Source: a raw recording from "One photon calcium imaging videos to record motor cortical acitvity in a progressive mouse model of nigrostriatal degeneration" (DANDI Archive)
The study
MitoPark mice gradually lose nigrostriatal dopamine neurons. The authors imaged excitatory neurons of primary motor cortex (M1) in freely moving MitoPark and control mice during a reach-to-grasp task, repeatedly at several ages, to ask how cortical activity and skilled movement relate to declining striatal dopamine.

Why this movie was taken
It is one of many recordings in that longitudinal set: MitoPark mouse ncb1899, 14 weeks, cells listed as layer 5 intratelencephalic (IT) neurons. Viral CaMKII-GCaMP6f brightens as calcium rises with firing. M1 is seen from the side through a prism GRIN lens with a head-mounted microscope at 20 Hz. Left: fluorescence with out-of-focus glow; any vessels look dark. Right: the same field as local dF/F minus its 25 px blur, which removes field-wide changes, zeroed at each pixel's 25th percentile (black -0.6%, white +7.1%); active neurons flash bright, but vessel edges can also show with motion or width changes. The clip is a 59.45 s excerpt (raw frames 6631-7827 of 24697), 7 raw frames averaged per frame (about 0.35 s), so brief events are blunted. No motion or bleaching correction. No reach times; scale not recorded; orientation may be rotated or mirrored.

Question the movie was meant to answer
Where and when do M1 neurons show calcium activity in this animal at this age, and how is it distributed across the field?

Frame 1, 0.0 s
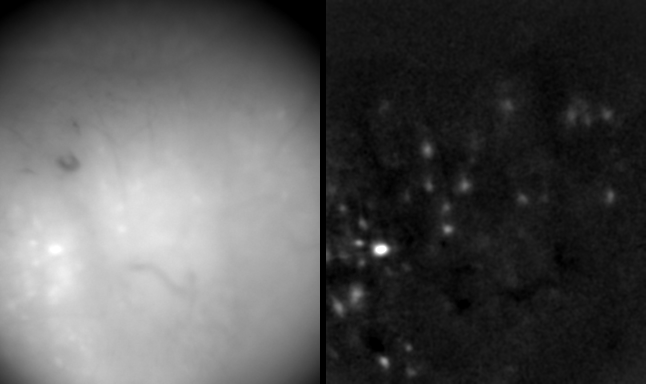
Excitatory neurons of M1 are being filmed in a moving mouse. The listed layer 5 IT cells are known from other work to project to cortex and both striata, where dopamine adjusts how their input drives movement-related circuits. In MitoPark mice, loss of the mitochondrial factor Tfam from dopamine neurons causes their slow degeneration, with motor decline typically emerging around this age. The cortical cells are therefore not the direct target of the mutation; the experiment asks how their firing changes as dopamine falls. When a neuron fires, calcium enters through voltage-gated channels and GCaMP6f brightens, then fades over hundreds of milliseconds as calcium is cleared.

At this moment a sparse subset of neurons, roughly two dozen compact, soma-sized spots, sits above its own low baseline. One neuron far exceeds the rest and is also bright in raw fluorescence, probably from a burst of spikes. It lies within the densest active group, at one edge of the field beside strong glow; weaker cells are scattered across the middle and far side. The dim outer band is nearly silent, but poor illumination or low expression could explain that as well as inactivity. Dark curved vessels supply the tissue. A single frame cannot show whether these cells fired together or are at different stages of decay.

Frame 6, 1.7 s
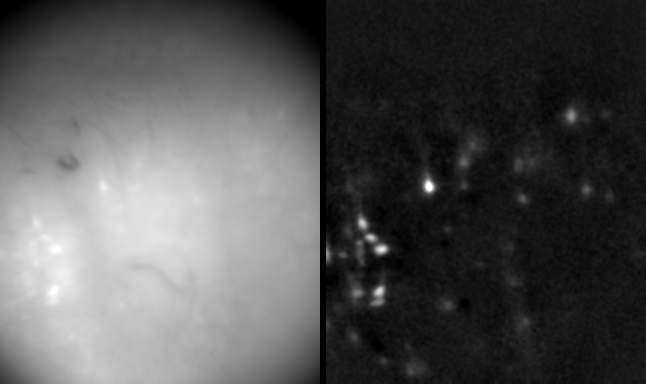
M1 is turning over its active set: neighbouring neurons are recruited one after another while others fall silent. Onsets and decays are now clearly staggered, though cells already bright at the start could still have fired together. A mid-field neuron climbs steadily from a faint signal to one of the brightest in about 1.5 s, a ramp that suggests repeated spiking, with calcium entering faster than it is cleared. In the dense edge group, the neuron that was brightest at the start stays high for at least a second, probably through continued firing, then weakens. Cells beside it brighten from about 0.7 s, and a pair further along the group follows, strongest at the end. Several earlier mid-field cells fade meanwhile, and vessels hold position, so tissue movement is an unlikely cause.

The mid-field neuron and one edge cell show faint tails pointing the same way, probably apical dendrites of pyramidal neurons seen side-on. Shared input, perhaps movement-related, could drive the clustered recruitment, but no behaviour is available to test this.

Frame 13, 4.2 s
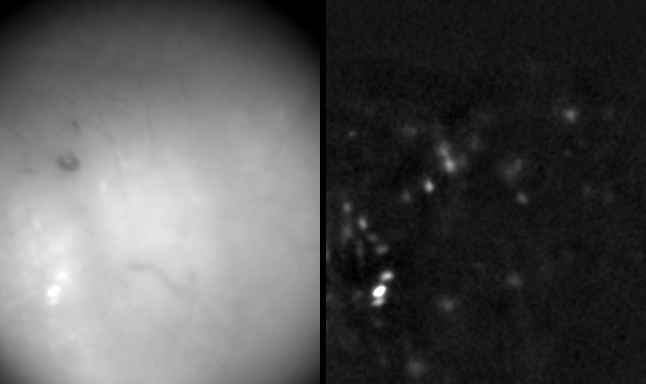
Activity in the edge group is narrowing onto one small cluster while its other members quieten. The lower pair of neurons keeps climbing to about 2.8 s and stays strong, and from 2.4 s a third cell touching them joins in, brightest around 3.5 s. Sustained calcium in the brightest cell for well over a second probably means continued firing. The upper edge cells decline together, although faint new signals appear beside them at the end.

The mid-field neuron dims gradually over about 2 s, its dendrite-like tail fading before the soma. In other work GCaMP6f clears faster than this after a brief burst, so its spiking probably tapered off rather than stopping; calcium buffering by the indicator could also slow the fall. Close to it, a diffuse forked signal appears by 3.5 s and condenses into a compact spot with a trailing streak by 4.2 s, probably a newly recruited soma and its dendrite. Surrounding cells hold position, so this is not the earlier neighbour shifting.

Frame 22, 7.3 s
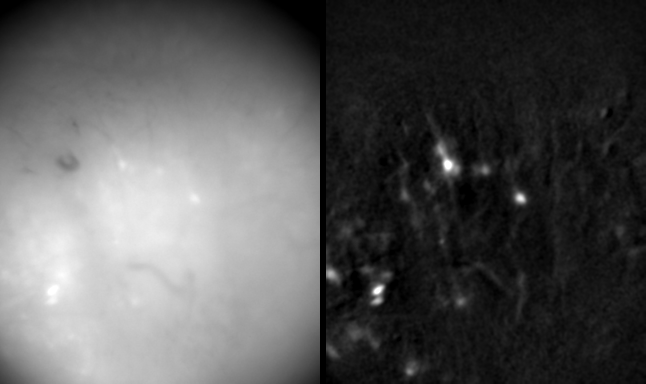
M1 shifts its strongest activity from the edge group toward mid-field. The cell recruited at 4.2 s brightens, becoming the strongest mid-field signal by 7.0 s and visible in raw fluorescence. Further across, another neuron climbs gradually over about 2 s and stays high, probably through repeated spiking, while one between them peaks near 6.3 s and then weakens. The edge group's upper members and the earlier mid-field neuron fade; its brightest cell persists but weakens, and a cell at the field margin joins from about 5.2 s.

What I called the recruited cell's dendrite is probably partly a second neuron, because it briefly outshines the supposed soma around 4.9 s.

A beaded process below this pair is clearest at 7.0 s and reaches a faint lower spot, perhaps a deeper neuron's apical dendrite. By 7.3 s, vessel edges and fine streaks also emerge and cells shift slightly together, so tissue movement or a focus change may contribute to these fine processes, but not to the earlier, sustained soma rises.

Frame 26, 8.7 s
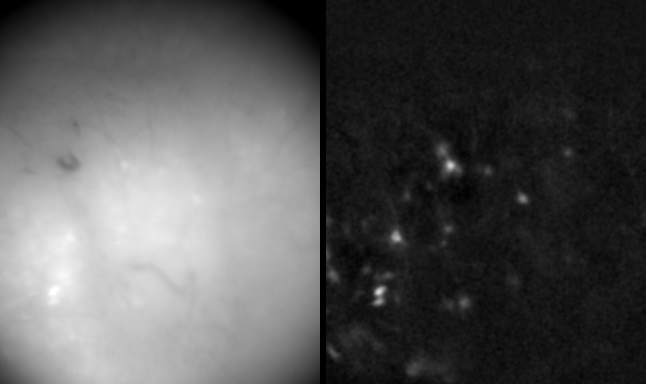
M1's strong mid-field firing is easing while a few neurons, mostly between that cluster and the edge group, are recruited. The brightest mid-field neuron and the one further across lose signal gradually over about 1.4 s, again more like tapering spiking than an abrupt stop. A nearly silent neuron nearer the edge group appears at 8.0 s and peaks near 8.4 s. Its triangular soma and faint process, pointing the same way as the earlier tails, fit a pyramidal cell. A smaller cell beside the beaded process joins at 8.0 s, and a weak one on the far side by 8.7 s. The edge pair persists, slightly dimmer, probably still firing.

Vessel outlines vanish by 8.0 s, supporting a transient tissue movement at 7.3 s. Settling focus could have helped reveal the new cells, but the triangular one keeps brightening afterwards. The thin process toward the lower spot outlasts the outlines until about 8.4 s, which strengthens the dendrite reading.

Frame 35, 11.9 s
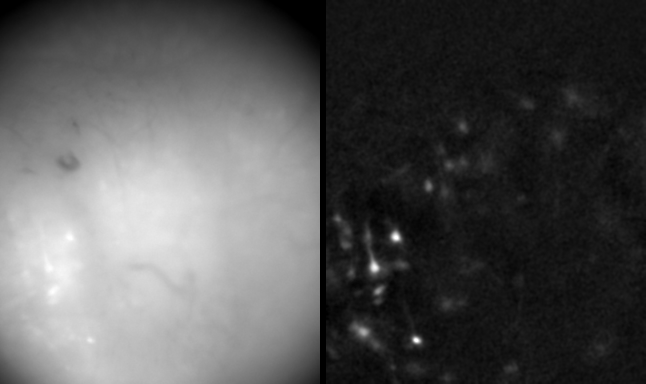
M1 swings its strongest activity back to the edge group, this time through different neurons. The mid-field cluster and the cell further across keep fading, and the edge pair that fired for so long weakens. From about 10.5 s, a neuron just beside that pair climbs for over a second together with a long, straight process, and another lower in the group does the same with a thinner one. Both somata are bright in raw fluorescence by 11.9 s. The processes run parallel, strengthening the apical-dendrite reading; backpropagating spikes probably carry calcium into them, though local dendritic spikes are possible.

The triangular neuron surges again, strongest from 11.2 s, so it was probably re-engaged rather than simply decaying. Two mid-field cells also rise from 10.5 s but are dimming by 11.9 s, so the shift is partial.

Vessel edges flicker near 9.8 s, suggesting brief movement, but the soma rises continue well after it.

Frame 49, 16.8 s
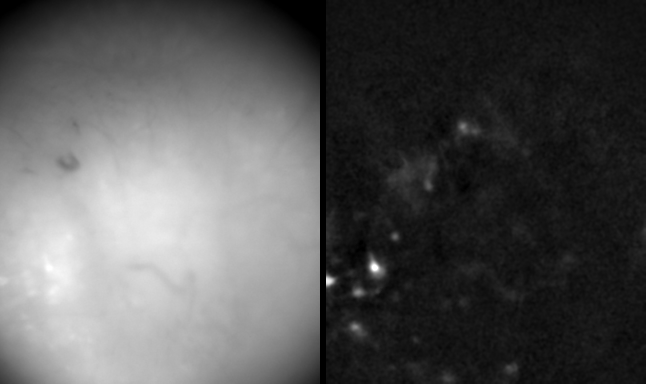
M1's activity contracts to a few persistent neurons in the edge group after a brief, broad recruitment. Around 12.6 s, edge, mid-field and some far-side cells are active together, with one mid-field neuron peaking; by 13.6 s most have weakened, which fits shared input that rises and withdraws. The lower neuron with the thin process is nearly silent by 14.3 s, and the triangular neuron fades gradually over about 5 s.

The neuron with the thick process stays bright throughout, probably through repeated firing. Its process shortens from 15.0 s and is almost lost by 16.8 s while the soma remains strong. Thin dendrites clear calcium faster, so slower firing or weaker backpropagation could explain this.

Turnover continues: a lower edge cell flashes near 15.0 s, and a margin cell, briefly active at 12.6 s, returns and persists. A diffuse mid-field patch strengthens again by 16.8 s, probably neuropil or out-of-focus cells, not one sharp soma.

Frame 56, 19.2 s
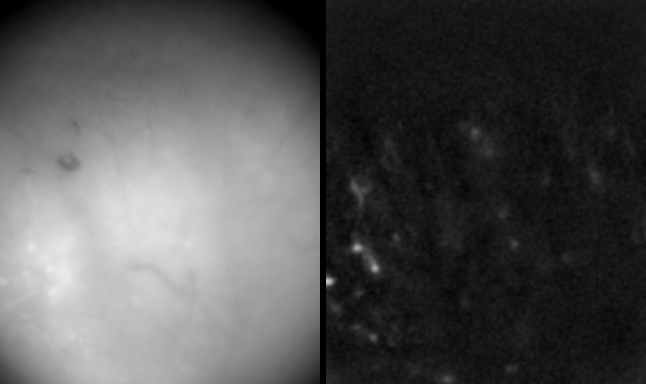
M1's persistent edge activity winds down, then passes partly to a neighbour. The neuron with the thick process dims gradually from 17.1 s, probably as its firing tapers, and the margin cell weakens more slowly. Just above the fading neuron, a faint spot present by 18.2 s brightens sharply at 19.2 s and shows in raw fluorescence, so it is probably a newly firing soma. The signal bridging the two could be the older neuron's process, overlapping neurites or a further cell.

Beyond that spot, a faint loop at 18.9 s becomes a forked structure by 19.2 s, its stem pointing back toward the spot. This could be a branching apical dendrite carrying calcium from the same cell, but no continuous link is visible. Vessel edges stay faint and the tissue is nearly still, so the fork's appearance together with the spot is more likely a calcium rise than a focus change.

Recruitment elsewhere is brief and weak: the diffuse mid-field patch fades by 18.2 s, while a neuron toward the far side appears at 17.5 s, peaks near 18 s and declines.

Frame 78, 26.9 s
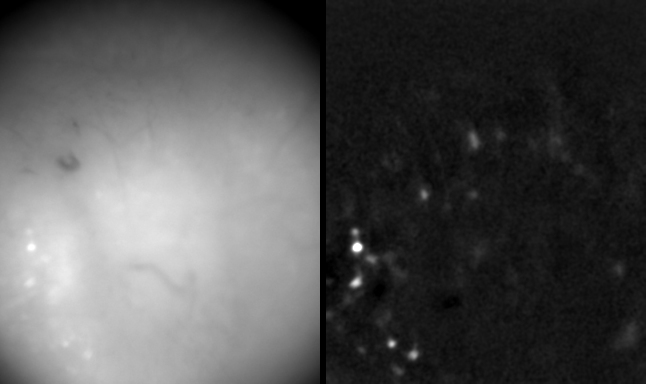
M1's edge group settles into sustained firing by a few neurons, while broader recruitment comes and goes. The soma that began firing at 19.2 s dips around 20.6-21 s, then climbs to the strongest signal by 23.1 s and holds for almost 4 s, conspicuous in raw fluorescence too. Such a plateau probably means repeated spiking that keeps pace with calcium clearance, though the display ceiling hides finer changes. A neuron below it strengthens by 24.5 s, and a lower cell rises more slowly and persists in repeated small surges. Meanwhile the old thick-process neuron falls silent, and the margin cell does so after a last surge near 21.7 s. Close neighbours join late, one beside the lower cell and a small one above the brightest.

Mid-field and far-side cells activate around 21.7-23.1 s and mostly weaken by 25.5 s, although a new mid-field neuron appears by 26.9 s.

The signal that bridged the spot and the old neuron resolves at 20.3 s into a soma of its own, and a faint line runs from it toward the forked structure. The fork disappears by 23.1 s, just as the plateau cell fires hardest, so it is more probably this in-between cell's apical dendrite than the plateau cell's.

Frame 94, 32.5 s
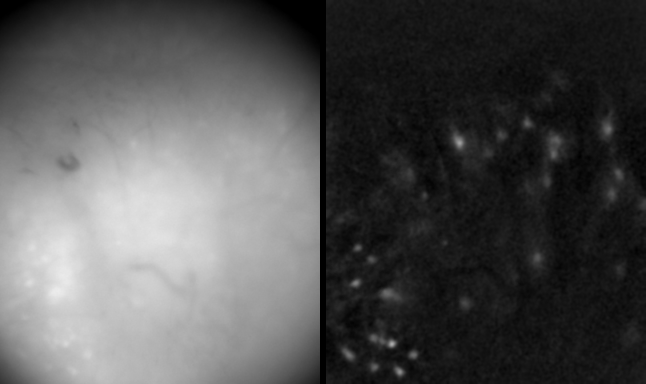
M1's edge group gives up its concentrated, sustained firing, and activity spreads to more neurons at moderate strength, mainly on the far side. The brightest edge soma, at its plateau at 26.9 s, dims steadily from about 28.7 s and is weak by 32.5 s. The neuron below it is still strong at 28.0 s, then follows, so both probably tapered off. By 32.5 s several lower-edge neighbours are active together. Some far-side signals jump at 30.1-30.4 s, but the number of clearly active far-side cells keeps growing, about doubling by 32.5 s. Such recruitment could reflect shared, perhaps movement-related input.

A deeper mid-field neuron appears at 28.0 s and strengthens by 29.7 s, with a long, thin process running up from it. It is probably the lower spot seen near 7 s, and the process shows here without vessel outlines, strengthening the apical-dendrite reading.

Vessel edges and streaks sharpen at 30.1-30.8 s, when the tissue shifts briefly. The first far-side jumps are therefore uncertain, but the edges have faded by 32.5 s, so the later recruitment is more secure, and the edge decline began before the shift.

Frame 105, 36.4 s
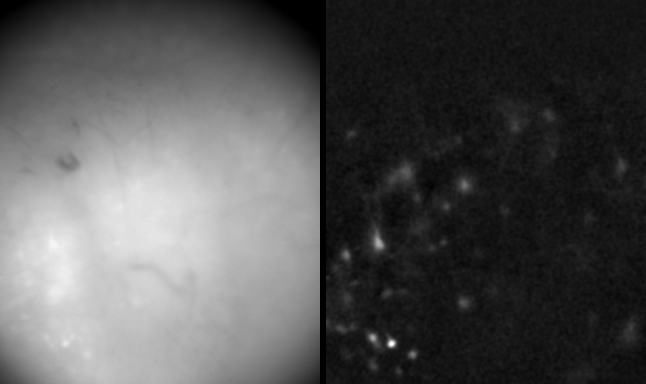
M1's far-side recruitment collapses over about 3 s, leaving a few edge neurons firing while new cells join nearby. The far-side neurons stay active until about 33.9 s, then decline together and are mostly faint by 35.7 s. This joint decline fits withdrawal of shared input, though movement cannot be excluded as vessel streaks flicker near 33.9 and 35.7 s. The deeper mid-field neuron fades too, but returns weakly by 36.4 s, so it follows its own course.

Within the edge group, one soma peaks sharply at 33.2 s and then decays over about 3 s, so its firing probably tapers. Below it, two neighbours change places: one rises first and is strong from 33.2 to 35.0 s, while its partner surges at 34.6 s, dominates by 35.0 s and surges again near 36 s, suggesting repeated spiking.

At the inner side of the edge group, a triangular soma appears at 36.0 s, brightens sharply by 36.4 s and shows in raw fluorescence. It lies well away from the triangular neuron seen at 8.7 s, so it is another cell, close to the neuron that was brightest at the start. Its tapering process points toward a diffuse patch, probably an apical dendrite, though a continuous link is uncertain.

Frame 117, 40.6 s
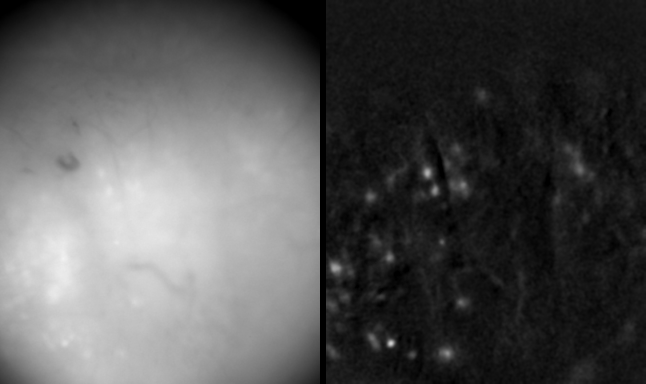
M1 keeps a few neurons firing while brief recruitment passes between nearby cells. The triangular neuron stays strong until 37.1 s, then tapers over about 2 s; a cell beside it, with its own faint process, peaks near 38.5 s as it dims. Below them, another neuron surges from 37.1 to 37.8 s and falls to about half by 38.8 s, a decay no faster than its neighbours', so it need not have fired a shorter burst. Two more edge cells flank it from 38.5 s. The dominant lower-edge soma outlasts all these, probably through repeated spiking, and weakens only by 40.6 s.

The deeper mid-field neuron strengthens around 37.8 s, when its thin process reappears without vessel outlines, then fades before the soma. This again fits an apical dendrite that clears calcium faster.

The brightest mid-field signal broadens by 39.2 s, probably as an adjacent cell joins. A neuron nearer the edge group climbs from 39.2 s and a low cell from 38.5 s, both strongest at 40.6 s. Widespread vessel edges at 40.6 s indicate tissue movement or a focus shift, so the abrupt appearance of the first neuron's close neighbour is less certain recruitment, although it shows in raw fluorescence.

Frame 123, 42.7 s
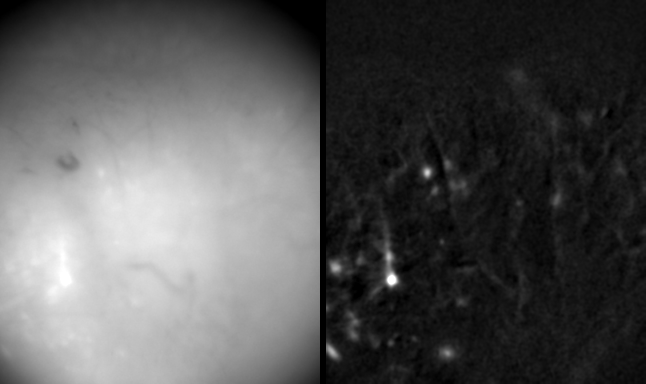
M1 concentrates its strongest activity in one edge neuron as several others wind down. Its soma, near-silent until 41.3 s, appears at 41.6 s and climbs for about a second to the display ceiling, conspicuous in raw fluorescence, probably through a burst or repeated spiking. It rises whether vessel edges are faint or sharp, so tissue movement is not the cause. A long process lights up along the earlier apical axis and a shorter one leaves the opposite side from 42.0 s, fitting apical and basal dendrites of one pyramidal cell, probably filled by backpropagating spikes. It lies about two soma widths from the thick-process neuron of 11.9 s, so it is a second pyramidal cell with a parallel dendrite. The spot along the apical process brightened first, at 40.9 s, so it is probably a separate, overlapping soma.

The dominant lower-edge soma fades steadily, and far-side cells are recruited only briefly, around 41-42 s. The brightest mid-field cell persists, but its close neighbour dims and stays weak when vessel edges return, making its earlier signal more likely real firing.

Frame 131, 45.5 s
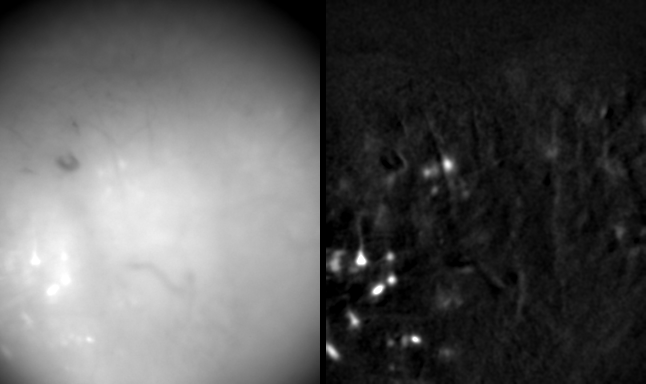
M1's edge group broadens from one dominant neuron to several firing together. The neuron that lit its dendrites at 42.7 s loses its apical signal by about 43.7 s, while its soma dims more slowly, consistent with tapering spikes and faster calcium clearance in thin dendrites. The spot along that process weakens, then strengthens again at 44.4 s without it, supporting a separate soma.

An adjoining neuron brightens abruptly by 43.7 s and holds, probably through repeated firing. It lies where I described a basal dendrite, so that earlier signal may have been partly this cell.

A second triangular neuron, nearer the margin, stays faint until 44.1 s, then climbs steeply. Its apical process appears with the rise, probably carrying backpropagating spikes. Lower edge cells also join and persist, so shared input is possible.

In mid-field, the brightest cell fades as one across the vessel rises over nearly 2 s. Vessel edges sharpen too, so movement may exaggerate that exchange.

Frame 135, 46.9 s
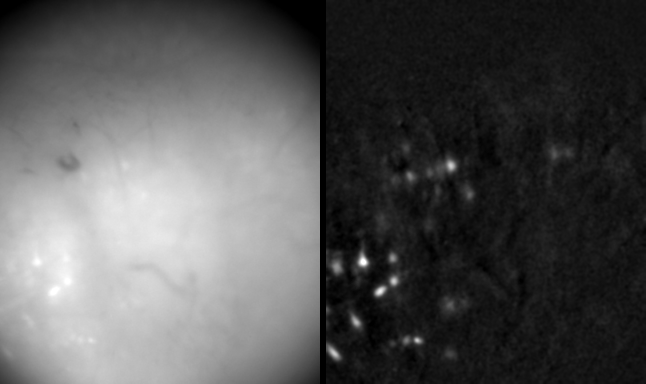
M1's edge group begins to wind down unevenly while weak recruitment continues in mid-field. The neuron that had lit its dendrites loses about 40% of its signal between 45.5 and 46.9 s, and the brightest lower edge cell nearly half, yet the other member of the bright pair barely changes. A small lower cell even fires briefly, peaking near 46 s. The first two declines begin before vessel edges disappear at 46.5 s, so the movement change cannot explain them, and their differing courses argue against one common withdrawal of input. The triangular neuron near the margin leaves the display ceiling only at 46.5 s. Its apical process shortens to a stub by 46.9 s while its soma stays bright, compatible with faster calcium clearance in the thin dendrite, but the ceiling hides any earlier fall in the soma.

In mid-field, the neuron across the vessel keeps most of its signal when the vessel edges vanish, then loses more by 46.9 s. Its earlier rise was therefore probably real firing, partly exaggerated by movement. A cell below it climbs from 46.2 s and peaks near 46.5 s, and a small one near the looped vessel emerges at 46.5 s and persists. The settling focus could have helped reveal this second cell.

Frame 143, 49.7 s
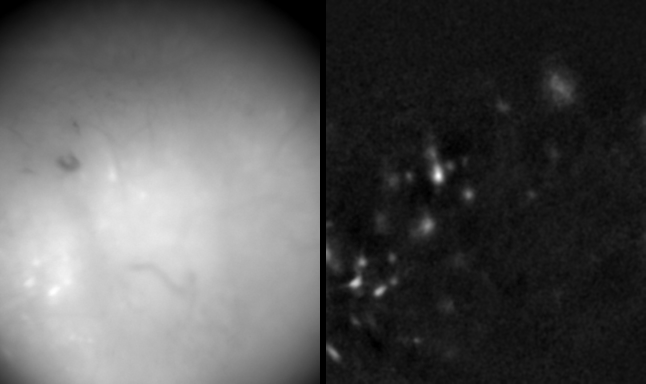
M1 hands its strongest activity from the edge group to mid-field as most edge cells keep winding down. The triangular neuron near the margin and the lower edge cells fade gradually, while one of the bright pair persists longest. The edge is not simply losing drive: between them, a neuron that only flickered around 47.9 s climbs from 49.0 s and stands out in raw fluorescence by 49.7 s.

Beside the dimming mid-field neuron across the vessel, a diffuse signal condenses into a soma that climbs for over a second to 49.3 s, probably through repeated spiking. A process parallel to the earlier apical axis appears by 48.3 s and brightens with it, probably its apical dendrite. Another cell below rises from 48.3 s. Vessel edges stay faint, so tissue movement is an unlikely cause.

A broad, blurred signal grows beside the dim outer band from 48.6 s, probably out-of-focus cells or neuropil. It lies at the band's inner border, where light is still moderate, so it does not show whether the darker band beyond could report calcium.

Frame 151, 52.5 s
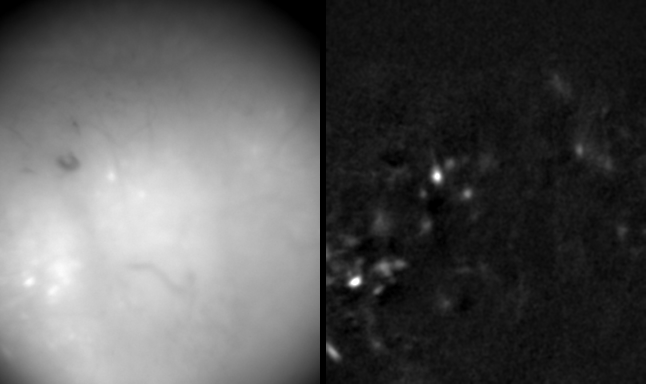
M1 sustains firing in one edge neuron and re-engages one mid-field neuron, while activity around them keeps turning over. The neuron that climbed from 49.0 s reaches the display ceiling at 51.1 s and holds, conspicuous in raw fluorescence, probably through repeated spiking. The long-persistent member of the bright pair beside it tapers instead, to less than half by 52.5 s, so the lead has changed hands. A patch on the inner side of the edge group emerges at 50.7 s and spreads into several blobs, probably overlapping somata and neurites.

The mid-field neuron with the apical process dims until 50.7 s, then climbs to its strongest by 52.5 s, suggesting a second bout of firing. Only a thin streak returns with it, so the broader process I described may have included another cell. A close neighbour fires briefly, peaking near 51.1 s.

On the far side, the blurred signal fades as a compact soma with a faint process appears below it at 51.1 s. Vessel edges sharpen by 52.5 s, so movement may exaggerate the last spread of the edge patch, but not these earlier onsets.

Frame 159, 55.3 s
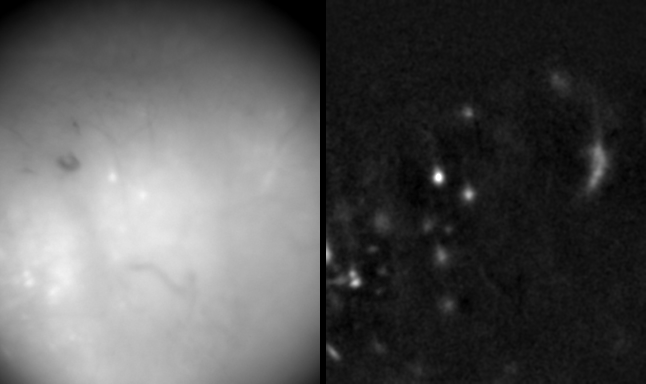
M1 divides its strongest activity between a few edge and mid-field neurons, while small cells are recruited in sequence around them. The edge patch has largely dissolved by 53.5 s, as the vessel edges vanish, so movement probably did exaggerate its spread. The persistent edge neuron is joined by a soma just above it from 53.5 s. Both are strong near 54 s, then weaken together, probably as firing tapers.

The mid-field neuron with the apical process dips until about 53.9 s and is re-engaged by 54.9 s, its faint thin process returning. Its lower neighbour follows the same course later, compatible with shared input. Below them, one small cell peaks near 54.2 s and another emerges by 54.9 s.

On the far side, scattered faint spots merge from 54.2 s into a broad, curved streak, brightest at 55.3 s and visible in raw fluorescence. It is too broad for a single sharp dendrite; overlapping out-of-focus neurites and somata are likely, although local vessel change cannot be excluded.

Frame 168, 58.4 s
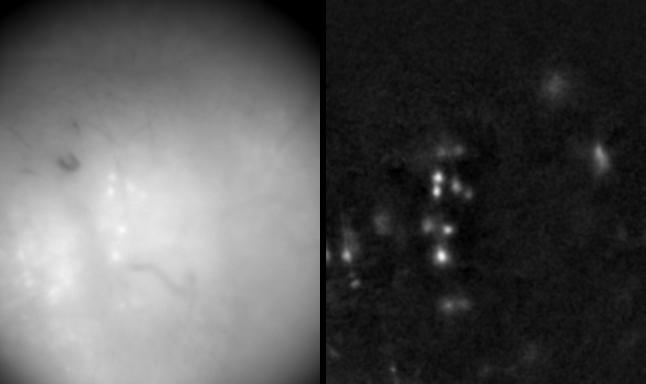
M1 recruits a compact mid-field ensemble as its edge pair and far-side activity wind down. The neuron with the apical process stays bright. A soma directly below it appears at 56.3 s, weakens by 57.4 s and returns strongly by 58.1 s, probably in two firing bouts. The lowest of these cells, which emerged at 54.9 s, peaks at 56.0 s, eases, then climbs from 57.0 s to its strongest. By 58.1 s small cells between them and a partner beside a still deeper cell have joined, so several onsets fall within about 0.7 s. Vessel edges stay faint, so tissue movement is an unlikely cause; shared input could produce this, though so could chance overlap among cells that turn over so often. The neighbour that followed the apical-process neuron at 55 s fades as another cell beside it rises, so recruitment remains cell-specific.

At the edge, another soma brightens by 58.1 s beneath a diffuse signal along the apical axis, possibly its dendrite.

The far-side streak shrinks gradually to a compact remnant, compatible with calcium clearing from neurites around a persistent soma, though a vessel change remains possible.

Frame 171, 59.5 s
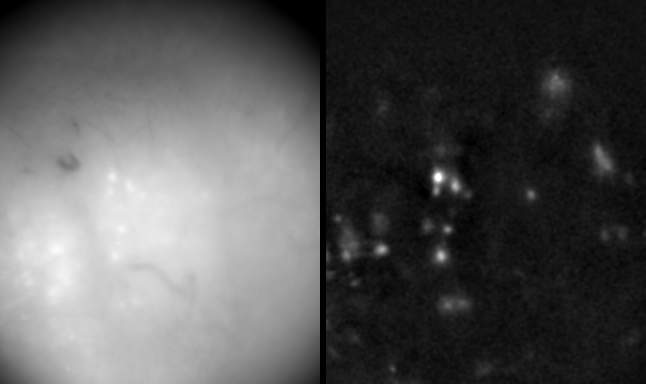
M1 breaks up the mid-field ensemble while recruiting separate neurons at the edge and on the far side. The neuron with the apical process climbs to the display ceiling again by 59.1 s, probably through renewed spiking, while the soma directly below it fades and their neighbour strengthens by nearly half. The lowest cell and the small cells between dim gradually, so any shared input was brief or is now weighted differently from cell to cell.

At the inner side of the edge group, a soma emerges at 58.8 s and climbs to 59.5 s, conspicuous in raw fluorescence. It occupies the place of the neuron that was brightest at 0.0 s, so the same cell has probably been re-engaged. Faint strands cross the apical axis toward the margin cell, possibly basal dendrites or passing neurites. An isolated far-side neuron rises over the same interval, and a weak pair beyond it joins by 59.1 s. Vessel edges stay faint, so movement is an unlikely cause.

The blurred signal near the outer band grows again, and the far-side streak lengthens slightly, so its steady clearance has stopped. Without reach times or control recordings, this turnover cannot be linked to movement or dopamine loss.

